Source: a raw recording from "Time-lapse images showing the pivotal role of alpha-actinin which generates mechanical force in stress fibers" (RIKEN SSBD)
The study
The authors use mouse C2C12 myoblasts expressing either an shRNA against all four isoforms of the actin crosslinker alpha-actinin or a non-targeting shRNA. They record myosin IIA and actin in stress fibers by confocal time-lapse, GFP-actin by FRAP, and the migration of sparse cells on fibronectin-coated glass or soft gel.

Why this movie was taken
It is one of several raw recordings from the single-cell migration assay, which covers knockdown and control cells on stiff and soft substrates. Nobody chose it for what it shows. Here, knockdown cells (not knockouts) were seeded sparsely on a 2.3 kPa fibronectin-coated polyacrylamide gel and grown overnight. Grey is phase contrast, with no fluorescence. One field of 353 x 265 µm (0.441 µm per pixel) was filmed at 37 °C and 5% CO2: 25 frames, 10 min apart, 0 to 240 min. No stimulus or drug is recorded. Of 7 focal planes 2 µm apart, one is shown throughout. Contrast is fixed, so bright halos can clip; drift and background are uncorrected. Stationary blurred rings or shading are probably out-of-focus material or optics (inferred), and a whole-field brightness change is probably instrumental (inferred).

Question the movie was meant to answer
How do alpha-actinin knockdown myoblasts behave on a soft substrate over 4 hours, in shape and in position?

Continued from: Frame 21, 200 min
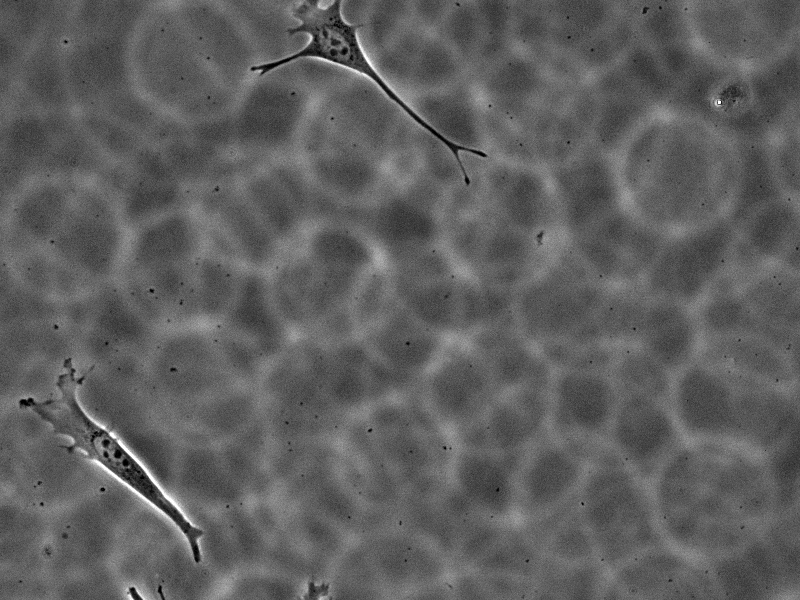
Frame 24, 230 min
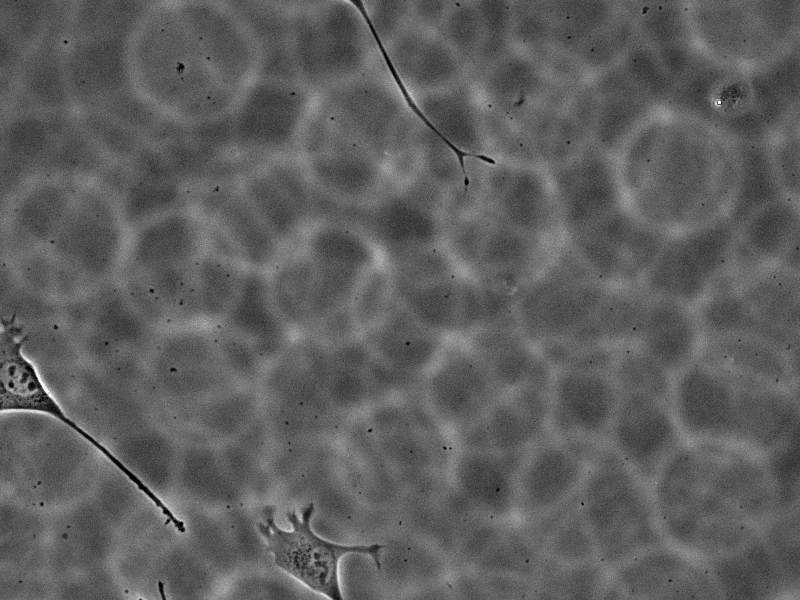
The lower daughter sustains its polarity: the front leads, and the rear now slips instead of holding until it snaps. Its nucleus advances about 20, 18 and 15 µm per 10 min, the longest steady run so far. The dense-tipped arms first re-spread into a lobed, ruffled lamella, probably through renewed Arp2/3-driven actin assembly. The rear tip stays put initially, then creeps about 5 and 8 µm, so its tail still stretches to roughly 70 µm. The knobbly tip may be folded membrane around weakening integrin adhesions.

The upper daughter crawls out of the field, leaving at least 80 µm of tail with both prongs nearly fixed. The tail's new bend, as the body veers, suggests an attachment along its length too.

A third cell enters with a broad lamella that becomes finger-like while one side arm lengthens. Long-lived rear anchors thus coexist with effective migration, though only controls could tie them to alpha-actinin loss.

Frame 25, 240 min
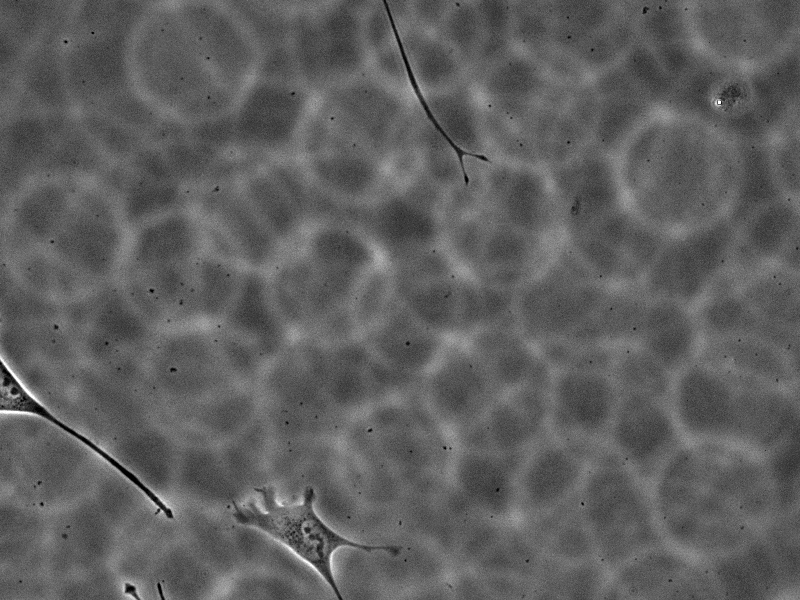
The lower daughter now moves front and rear together: its nucleus and tail tip each shift about 8 µm, so the tail stays near 70 µm instead of stretching. Rear adhesions are probably slipping as fast as the body advances, more slowly than before. Most of the tail smooths, as if folded membrane were being drawn back in, but its tip keeps a side knob, so this clearing is incomplete. The cell's front and part of its nucleus have passed out of view, so whether its spiky lamella has collapsed cannot be judged; the margin still visible is smooth, concave and probably tensed.

The upper daughter's fork stays nearly fixed while its tail swings about 12 µm at the field edge and loses its sharp bend, so the attachment I inferred along its length has released or never existed.

The third cell advances its nucleus about 12 µm behind a fingered front, while its side arm thins and lengthens.

Over four hours on soft gel, these depleted cells protrude, almost certainly divide and migrate, often with slow-releasing rears; only a comparison of many depleted and control cells could show what alpha-actinin loss changes.

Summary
Myoblasts crawl by assembling actin into protrusions, anchoring them through integrins and pulling with myosin II. Here alpha-actinin-depleted cells do this on a soft gel. The first cell had several arms and a process over 200 µm long (0 min). From 20 to 40 min its nucleus was no longer visible, it withdrew its arms, rounded and was drawn about 90 µm toward the process, probably by mitotic loss of adhesion plus elastic tension and contraction rather than crawling. Two lobes appeared by 50-60 min and re-spread by 70-100 min. Nuclei with nucleolus-like spots in both bodies by 90 min make division almost certain, although chromosomes were never visible.

The daughters pulled apart on a thinning link that was gone by 140 min. Each then alternated between competing fronts (150-170 min) and directed runs (180-240 min). Fronts collapsed and re-formed within 10-20 min, while some rear tips held much longer, stretching tails to at least 70-80 µm. Adhesion turnover probably limited the rear more than protrusion did, but neither adhesions nor stress fibers were imaged.

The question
The movie answers partly. In shape, these cells are compact or elongated, with thin arms, concave margins and long tails (0, 100, 160, 240 min). Fans and fingered lamellae form but rarely last. In position, they migrate in bursts: between 100 and 160 min the upper daughter's body moved about 90 µm net and the lower one's about 45 µm; the lower moved roughly another 80 µm by 240 min. The large 20-40 min shift should not count as ordinary migration, because the cell was rounded. One probable division dominates the record, both daughters share a lineage, and both pass out of the field, wholly or partly. Two control movies on the same gel also show long tails, fingered or ruffled fronts and one division, so none of these features by itself marks alpha-actinin loss. The few cells in these movies cannot establish a difference, and no stiff substrate is compared here.

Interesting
1. The rounding cell was displaced about 90 µm before dividing (0-40 min). One control cell dividing on the same gel shifted only about 14 µm as it rounded, then stayed in place until it cleaved. Adhesion is normally dismantled at mitotic entry (PMC9106588), so the unusual part may be a long process under one-sided tension. The displacement is certain; its cause is not, and one cell of each kind cannot show an effect of depletion. Imaging membrane, DNA and active integrin in many control and depleted cells would test this.

2. The link between daughters lasted until 130 min, stretched to about 75 µm and vanished as they crawled apart. It is probably a later contact rather than the original bridge, because the lower daughter's protrusion met its sister at 90 min and a lamella lay along her flank at 100-110 min (moderate confidence). If it was a bridge, traction need not have helped: high tension delays abscission in HeLa cells (PMC9730121). Midbody and ESCRT-III markers would distinguish these.

3. Rear tips stayed nearly fixed while bodies advanced (150-180 min; the upper daughter's fork, 200-240 min). This is clear, but a control cell on the same gel also held its tail tip within about 10 µm for 90 min, and another kept a long tail in place for 240 min. A review proposes that fewer crosslinkers mean less force on adhesions, less stable adhesions and faster migration (PMC11347286), which does not by itself predict late release. Weaker pulling on the rear could still delay detachment; this is a guess. Paxillin imaging with traction force microscopy, plus alpha-actinin rescue, would test it.

